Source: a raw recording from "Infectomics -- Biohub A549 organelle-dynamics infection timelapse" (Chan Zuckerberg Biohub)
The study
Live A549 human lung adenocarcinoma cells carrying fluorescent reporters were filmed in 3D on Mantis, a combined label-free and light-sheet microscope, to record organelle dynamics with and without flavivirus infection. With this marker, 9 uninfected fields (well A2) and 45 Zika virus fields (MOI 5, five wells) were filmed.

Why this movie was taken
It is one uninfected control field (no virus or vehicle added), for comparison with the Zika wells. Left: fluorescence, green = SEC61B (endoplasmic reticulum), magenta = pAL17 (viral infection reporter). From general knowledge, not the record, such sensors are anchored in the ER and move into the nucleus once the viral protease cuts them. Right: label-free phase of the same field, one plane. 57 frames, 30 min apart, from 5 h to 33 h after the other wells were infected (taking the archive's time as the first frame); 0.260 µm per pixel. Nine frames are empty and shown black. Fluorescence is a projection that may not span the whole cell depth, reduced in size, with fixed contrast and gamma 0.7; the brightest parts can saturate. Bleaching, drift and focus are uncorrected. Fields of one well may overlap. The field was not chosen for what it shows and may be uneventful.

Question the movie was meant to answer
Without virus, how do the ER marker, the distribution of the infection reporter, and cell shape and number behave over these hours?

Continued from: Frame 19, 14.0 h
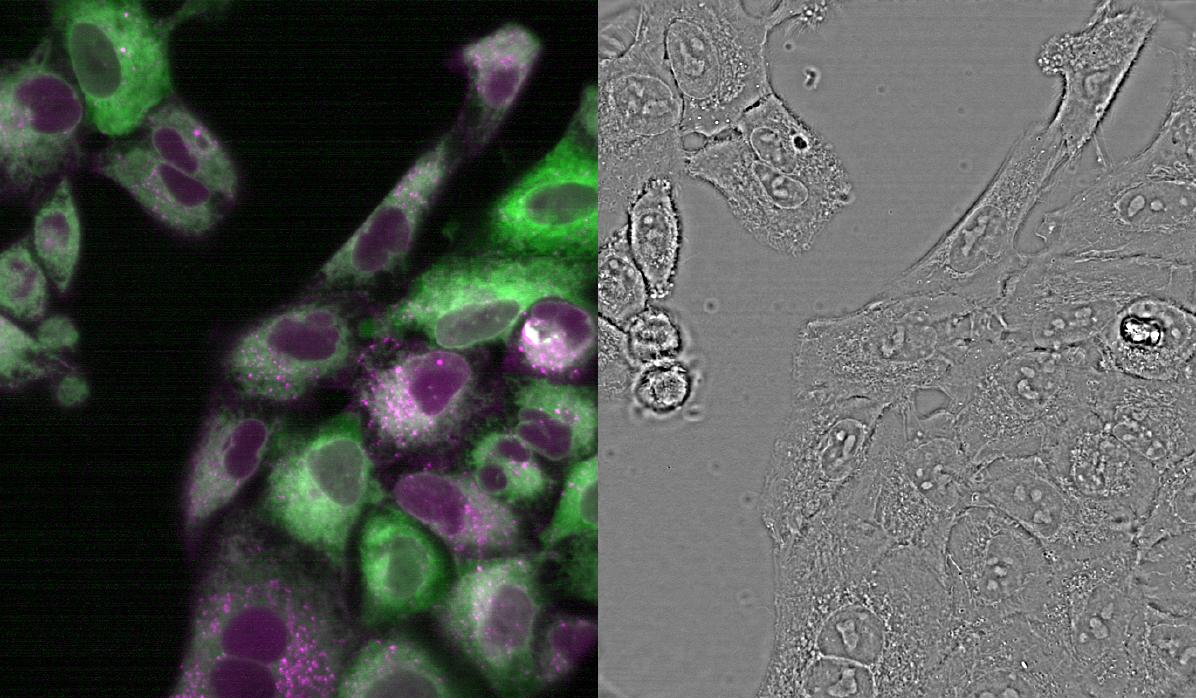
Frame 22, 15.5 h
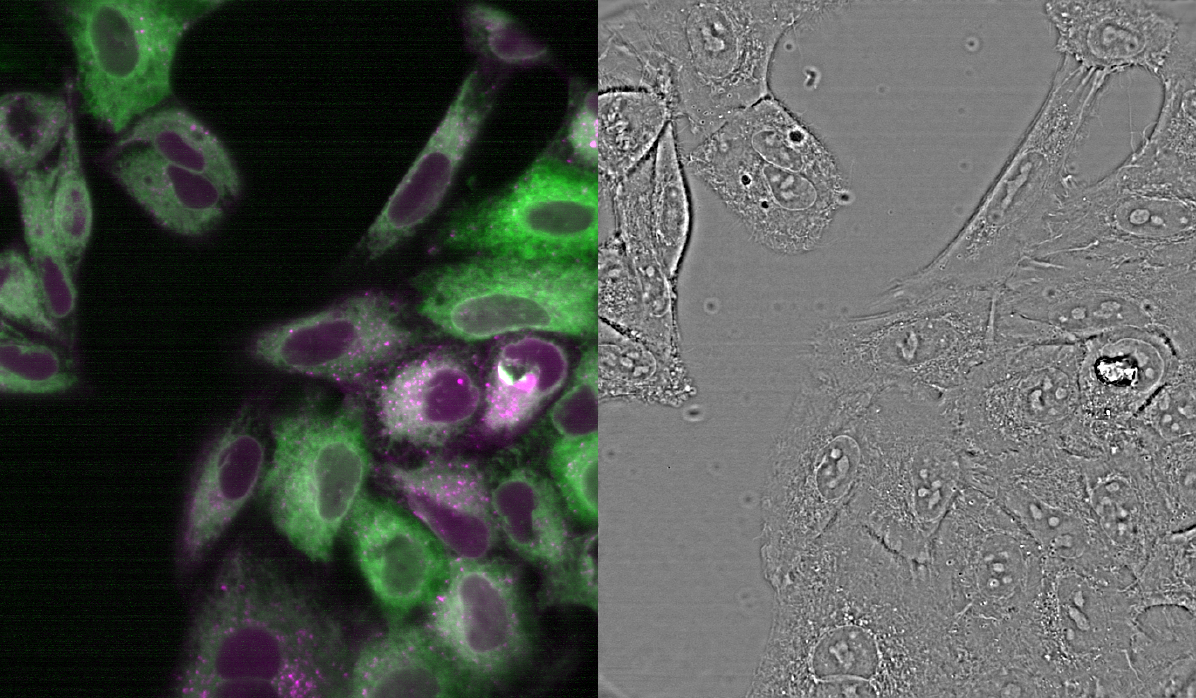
The recently divided daughter inside the island resolves its split nucleus. Its two pAL17-filled bodies form one lobed nucleus by 14.5 h, which enlarges and smooths to a bean shape by 15.5 h. That favours a lobed nucleus re-forming around ER and centrosome over missegregation, though a tiny micronucleus could be missed. Its sister's nucleus also smooths, as expected when import and chromatin decondensation expand it.

Outside the island, the two spherical daughters flatten into spread cytoplasm by 14.5 h, and a pAL17-containing nucleus is clear in each by 15.0 h, so they return to interphase within about an hour.

The leading outward cell broadens into a fan at 15.0 h, leaving fibres toward the stretched apex cell, whose nucleus becomes a smooth ellipse along its axis. At the free edge behind, a lobed nucleus smooths as its cell tapers toward open substrate, so tension can probably unfold nuclei.

One nucleus stays curved around a dense, strongly refractile inclusion, perhaps engulfed debris, whose brightness may be partly autofluorescence.

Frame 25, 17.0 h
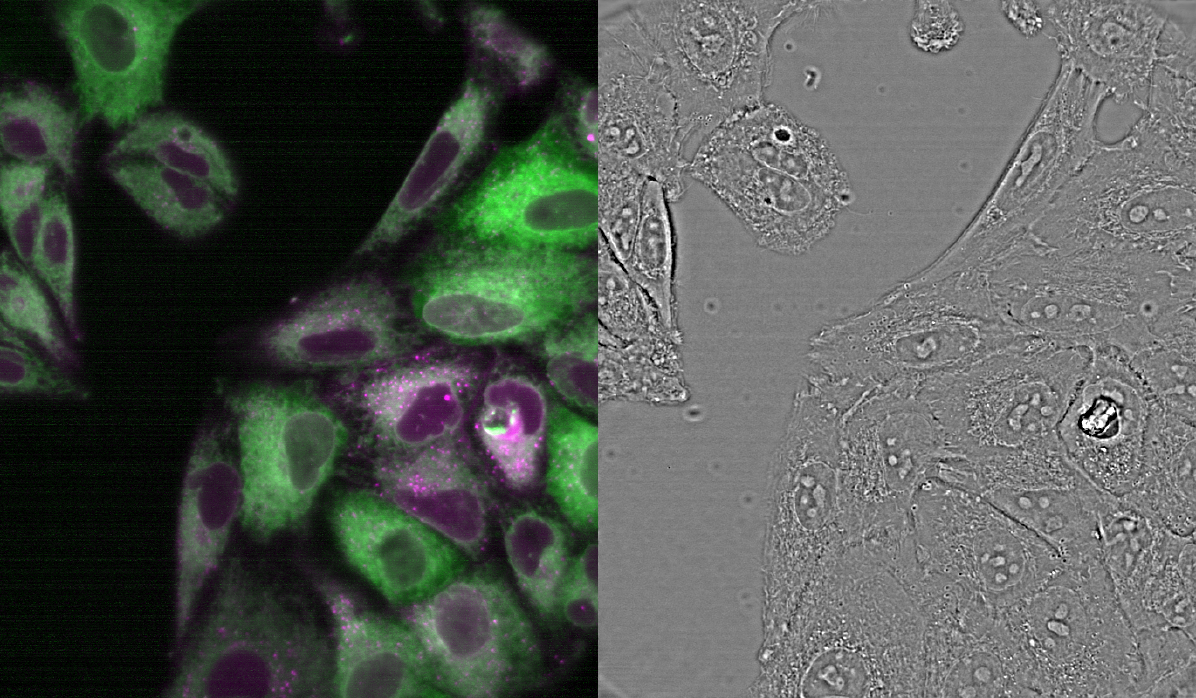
The island now consolidates, and no cell fully in view inside it divides, though near its lower margin a compact cell without a clear nucleus at 16.0 h has a small pAL17-filled one by 16.5 h, probably a mitotic exit. The window between the upper cell and the island shrinks to a small hole as neighbouring lamellae spread into it. The stretched cell and the leader form a smooth concave edge, probably under contractile tension, and the leader's nucleus narrows and turns along its cell's axis.

In the separate group, a rounded cell whose ER-free centre held little pAL17 at 15.5 h flattens and shows a lobed, pAL17-filled nucleus by 16.5 h, smoother at 17.0 h. Mitotic exit would explain this, but the field edge prevents me from identifying a sister.

Reporter is declining. In the large binucleate cell, which has not divided, nuclear pAL17 is about a quarter of its 5.0 h level. Dilution by division cannot explain that; bleaching, turnover or thinning could.

Folding continues without division: the pAL17-bright cell's nucleus gains notches facing its puncta, while a SEC61B-rich neighbour's creased nucleus becomes smoothly oval. The inclusion shifts within its cell and the nucleus still curves around it, keeping its pAL17.

Two ruffled, weakly fluorescent bodies push in at the upper margin, probably cell tips whose bodies lie outside the field.

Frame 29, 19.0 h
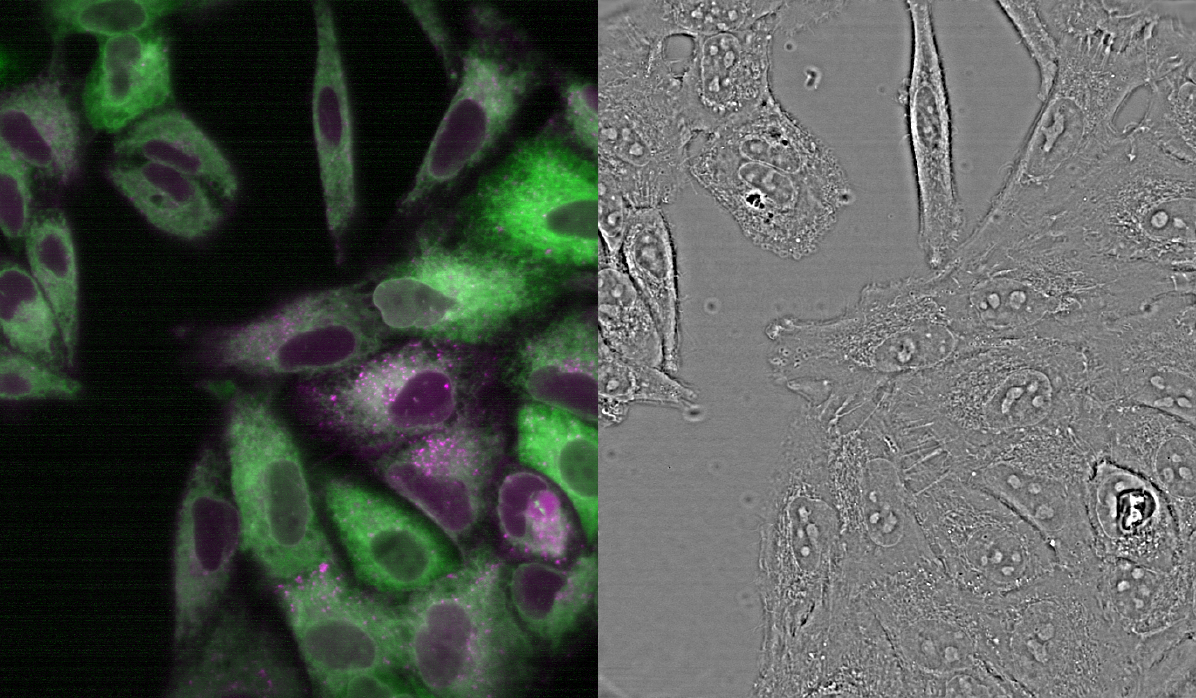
Proliferation and migration both continue without virus. The SEC61B-bright cell above the side-by-side pair goes from one oval nucleus at 17.0 h, through patchy ER without a clear nucleus at 17.5 h, to compact blebbing bodies at 18.0 h. By 19.0 h two spread cells have ER-rimmed nuclei, so mitosis and re-spreading fit within about two hours.

One of the ruffled tips at the upper margin proves to lead a spindle cell, whose pAL17-filled nucleus enters by 18.0 h and which reaches the stretched cell by 19.0 h. The other was probably similar, as a second process appears nearby. Both fit cells migrating into the open gap.

The island's leader pushes out a protrusion that forks by 18.5 h. Behind it, a SEC61B-rich cell's nucleus pinches at its rear, then rounds up ahead of most of its ER, suggesting it is pushed or pulled by the cytoskeleton. The inclusion-bearing cell slips past its neighbours, trailing retraction fibres; its curved nucleus still retains pAL17.

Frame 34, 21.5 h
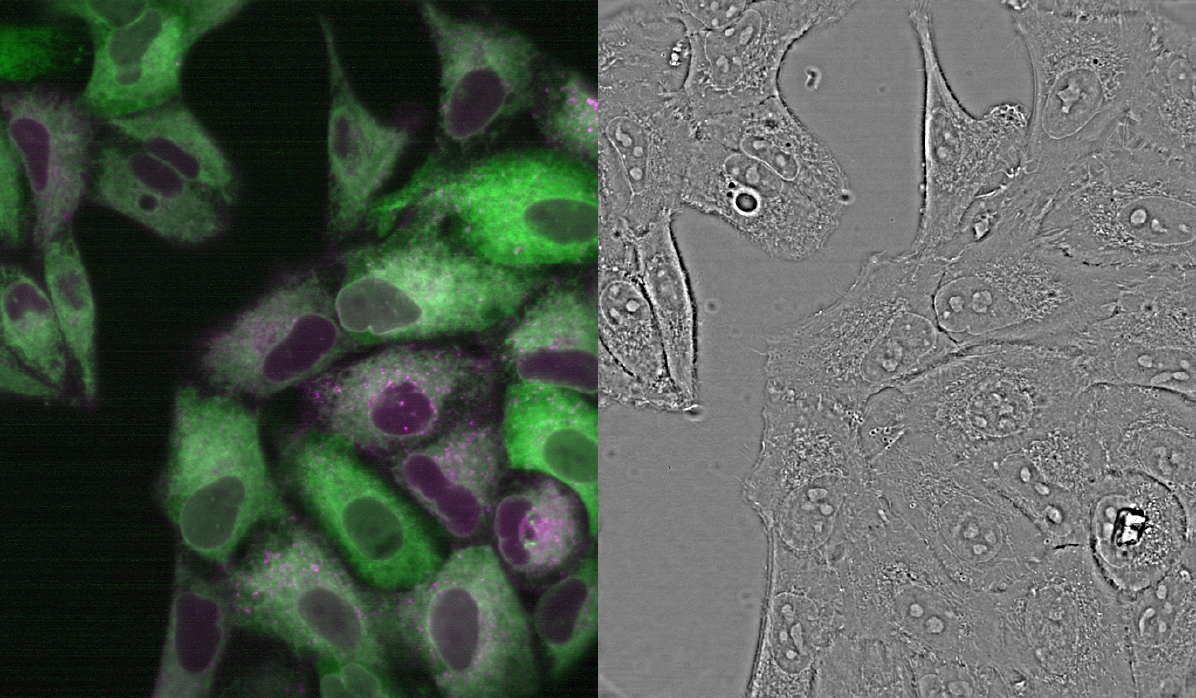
The island's free edge now advances by cells changing places, and no fully visible cell divides. A SEC61B-rich cell pushes small ruffled lobes over open substrate from 20.0 h. Its nucleus moves to the edge by 21.5 h, while the slender cell once outside it shifts away along the margin. The leader's forked protrusion is gone and its front broadens, so that advance was not sustained. The spindle cell turns triangular from 21.0 h, swinging a ruffled lamella toward the stretched cell, now shorter and broader. New contact or a repolarised front could explain this.

One of the formerly vacuolated cell's daughters forms a round vacuole that excludes SEC61B and pAL17. It grows where refractile granules lay, so it is perhaps endolysosomal or macropinocytic, and vacuolation needs no virus.

A SEC61B-rich cell's nucleus infolds at 20.5 h and largely recovers by 21.0 h, while a pAL17-filled nucleus narrows at its waist without losing reporter. Puncta over another nucleus probably lie above or below it, superimposed by projection.

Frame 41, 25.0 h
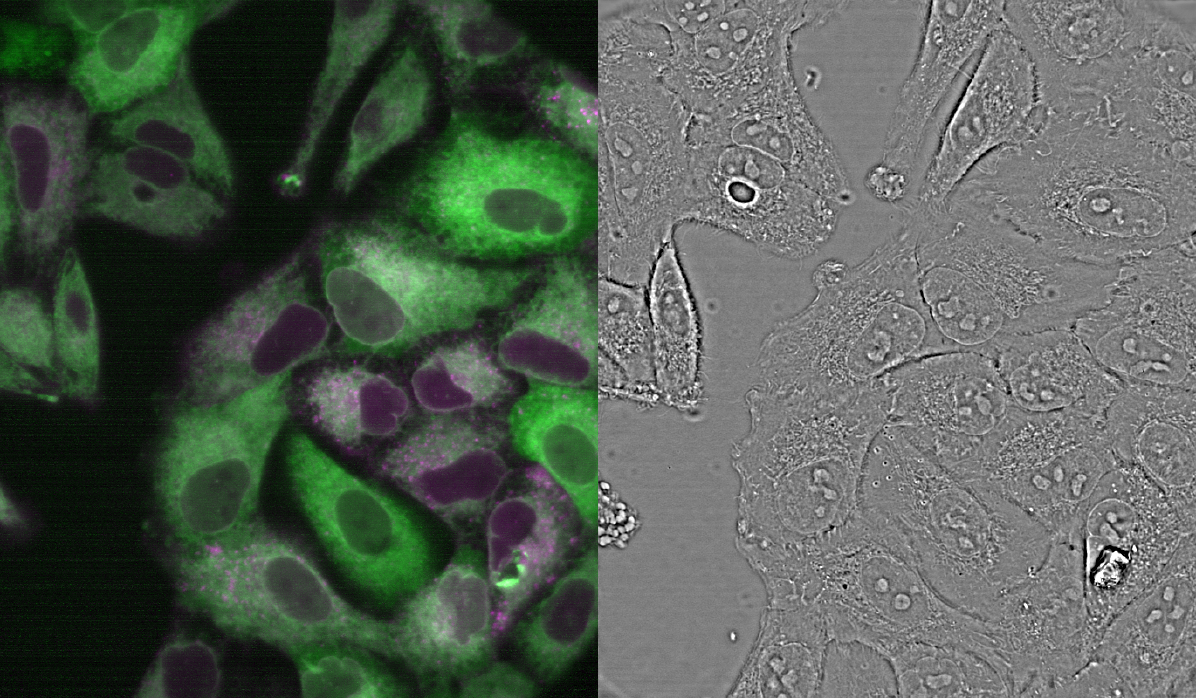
Two cells inside the island complete mitosis. The first loses its nuclear pAL17 by 22.0 h, with reporter spread through the cell and puncta surrounding a dark zone that probably holds chromosomes. It becomes two daughters by 22.5 h, and both nuclei are refilled by 23.0 h, though still notched beside the ER-rich centre at 25.0 h. A lower neighbour has ER invading a rimless, dark centre at 22.0 h while phase contrast shows a coarse chromosome-like texture. By 22.5 h it has shrunk, and a second small cell with a re-forming nucleus lies next to it at the field's lower margin. Both have rimmed nuclei by 23.0 h, with a bright thread between them that is probably a midbody, so these are very likely sisters.

The refractile inclusion moves to one end of its elongating cell, and the formerly curved nucleus becomes more oval, still holding pAL17. This strengthens the case for reversible mechanical deformation. The waisted nucleus nearby also broadens into a single body.

The triangular cell becomes a compact spindle while a second cell sends a process with a ruffled or blebbing tip beside it. The vacuole persists without obvious harm.

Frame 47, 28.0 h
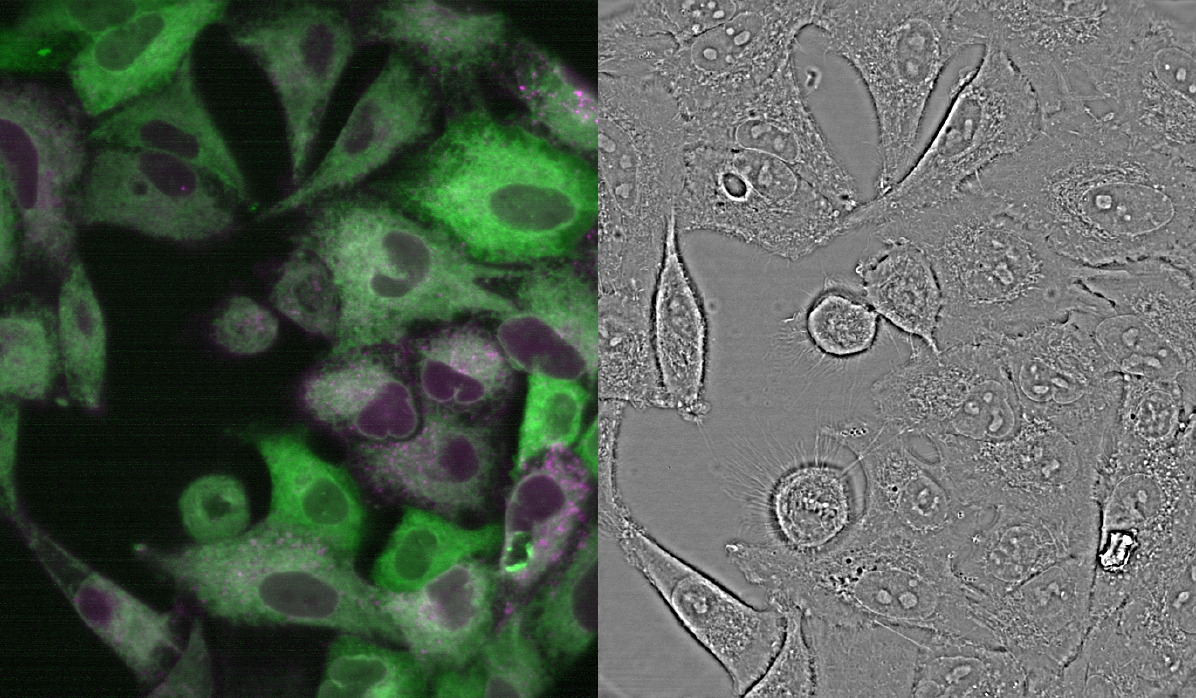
Division now opens up the island's free edge: one mitosis finishes, two more begin there, and the right-margin cell probably divides too. The SEC61B-bright cell rounds by 26.0 h, its ER wrapped around a dark zone probably holding the chromosomes. It becomes two blebbing bodies at 26.5 h and two spread daughters with ER-rimmed nuclei by 27.0 h. The upper free-edge cell loses nuclear pAL17 by 27.5 h, with dark chromosome-like strands amid ER, then forms two bodies by 28.0 h, likely daughters not yet refilled with reporter. The lower edge cell becomes a sphere held by long retraction fibres, exposing the substrate.

Its nucleus was notched at 27.5 h, just before rounding, so folding may sometimes precede mitosis, perhaps through centrosome pulling. The upper neighbour's nucleus has been deeply notched since 26.5 h and still has an intact rim, so whether its fold is also linked to division remains open.

The two spindle-shaped cells extend processes that reach the separate group by 28.0 h, starting to link it to the island.

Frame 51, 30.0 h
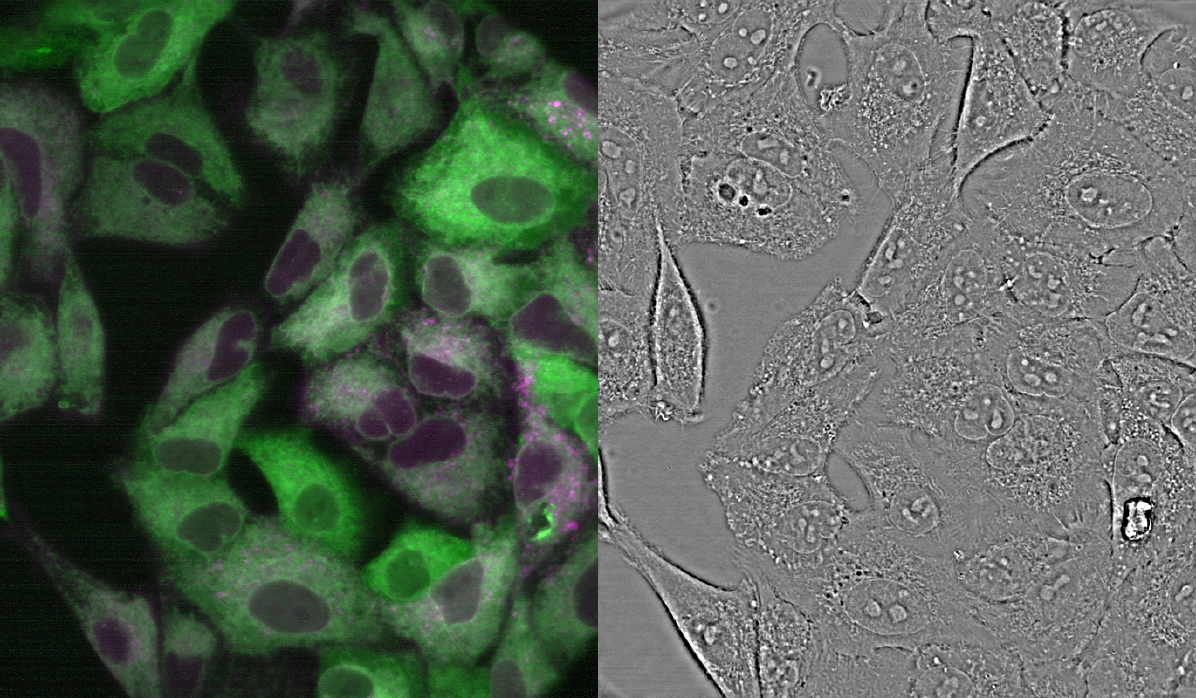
A wave of divisions closes part of the free edge. The upper edge cell's two bodies prove to be daughters: pAL17 refills both nuclei by 28.5 h, and their blebbing edges then flatten. The lower sphere divides by 28.5 h, and its ER-rimmed, low-pAL17 daughters are re-spreading by 29.0 h. By 30.0 h these four cells line the edge where open substrate had been.

The deeply notched neighbour divides as well. At 29.0 h its SEC61B surrounds a narrow dark zone, probably the metaphase plate, and by 29.5 h two daughters have rimmed nuclei, which smooth by 30.0 h. Yet the adjacent pAL17-filled nuclei stay folded or cleft without dividing, so notching does not reliably predict mitosis. A rounded cell at the upper margin at 29.5 h probably becomes the two cells there at 30.0 h.

The spindle-shaped cells broaden, one spreading a thin, ER-poor lamella that narrows the window to the separate group. The vacuole gives way to several smaller ones, perhaps by fission or new formation.

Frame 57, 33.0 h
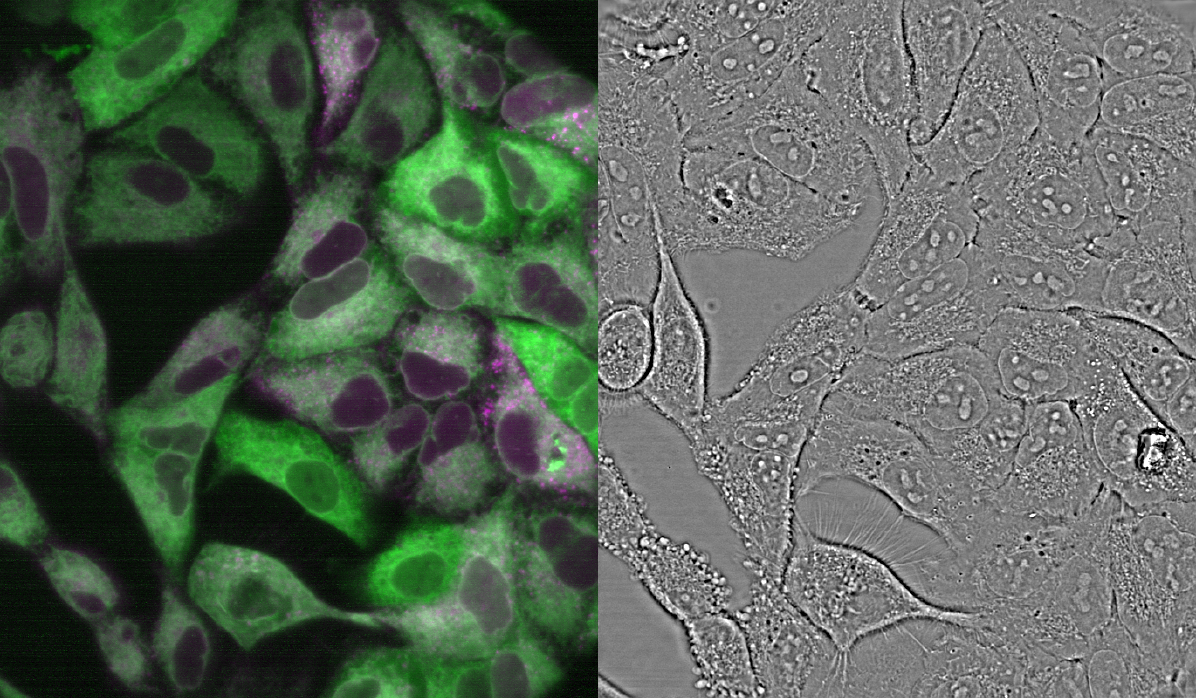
Division continues to the end of this uninfected movie. Inside the island, a pAL17-filled cell loses its nuclear reporter by 30.5 h, puncta and ER surrounding a dark zone; by 31.5 h it is two daughters, and pAL17 refills both nuclei. The large SEC61B-bright cell loses its nucleus by 31.0 h and becomes two cells with ER-rimmed nuclei by 32.0 h. A tapered cell in the open gap beside the big edge cell withdraws its long process, rounds at 31.0 h on retraction fibres, and divides by 31.5 h. At 33.0 h the big lower-edge cell has shrunk, leaving retraction fibres and ER around a probable chromosome zone, and a sphere in the separate group has probably entered mitosis too.

Most of these nuclei were smooth beforehand, whereas a budded and a bilobed nucleus smoothed without dividing, so folding is neither necessary nor predictive. An edge daughter's cell now touches the separate group, and the vacuoles shrink.

Without virus, then, cells multiply and ER networks re-form after mitosis. Nuclear pAL17 is still detectable but much fainter than at the start, and it stays below the level of the surrounding cytoplasm. A Zika effect should therefore show as nuclei brighter than their own cytoplasm.

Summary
Uninfected A549 cells grow, divide and migrate as an adherent epithelial sheet. SEC61B marks ER networks and nuclear rims. Without virus, pAL17 is mainly an ER-like cytoplasmic signal plus puncta, with a weaker diffuse pool inside nuclei from 5.0 h on. At mitosis, cells shrink or round up, ER surrounds a dark, probably chromosomal zone, and the nuclear pool disperses. Daughters regain ER rims and usually pAL17 within about an hour, as at 5.5–6.0, 13.0–14.0, 22.0–23.0 and 30.5–31.5 h. The most economical explanation is envelope breakdown followed by re-import of a small soluble pool.

The spindle-shaped sisters separated by 8.0 h, and a leader cell migrated outward from 11.5 h. From 17.0 h the island consolidated, while edge cells exchanged places around 21.5 h. No division was seen among fully visible cells from about 19 to 21.5 h, and many fell between 26 and 33 h, when more cells were present. Nuclei repeatedly folded and smoothed without abrupt reporter loss outside mitosis, although pAL17 dimmed steadily. By the end, cells had filled much of the open substrate and linked the island to the separate group.

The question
The movie answers most of it for this field. SEC61B remains a network with nuclear rims, re-forms after each division, and varies about fivefold between cells. In about 40 sampled nuclei, nuclear pAL17 was roughly 0.55 to 1.06 of the surrounding cytoplasm, and a second field of this well gave 0.5 to 1.0. In two Zika fields many nuclei became brighter than their cytoplasm; in the one measured, most sampled nuclei reached about 1.3 to 5 from 11.5 h on. Faint nuclear signal is therefore not evidence of infection, but strong nuclear enrichment is a usable readout. pAL17 also falls over time: one nucleus of the undivided binucleate cell drops to about a quarter between 5.0 and 17.0 h, so absolute brightness must be compared at matched times.

Nuclei in view rise from about 16 to about 40, counted by eye, and fluorescent cell cover from about half to over four-fifths of the field. Clear support comes from 5.0, 14.0, 21.5 and 33.0 h, plus the mitoses at 13.0–14.0 and 30.5–31.5 h. Cells crossing the field edges, uncorrected bleaching, projection and a single main field prevent a growth rate or true marker levels.

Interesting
1. A faint nuclear pAL17 pool exists without virus and returns after mitosis. Host proteolysis, incomplete tethering, free fluorescent protein or crosstalk could explain it. Mock-infected cells showed no evident translocation with a comparable sensor (PMC9640912). I am confident of the pattern, not the cause. A cleavage-site mutant, immunoblotting and parental cells would test it; photobleaching a nucleus would measure import.

2. Nuclei fold and recover, often with the notch facing puncta, or curve around a refractile inclusion (14.0–21.5 h). Centrosomal pulling, crowding or compression could cause this. I am confident that folding is reversible, but unsure of the cause; it does not reliably predict mitosis. Centrosome and lamin markers, with dynein or myosin inhibition, would help.

3. Bright pAL17 puncta fall about three- to fourfold per cell area between 5.0 and 30 h, and about threefold by 33 h in a second field of this well, but less when scored against local brightness. Much of the decline is therefore dimming rather than loss of vesicles. Bleaching or turnover could cause it; dilution by division cannot explain the undivided binucleate cell. I am confident of the decline and unsure why. LysoTracker, bafilomycin and fields imaged only at the end would separate these.

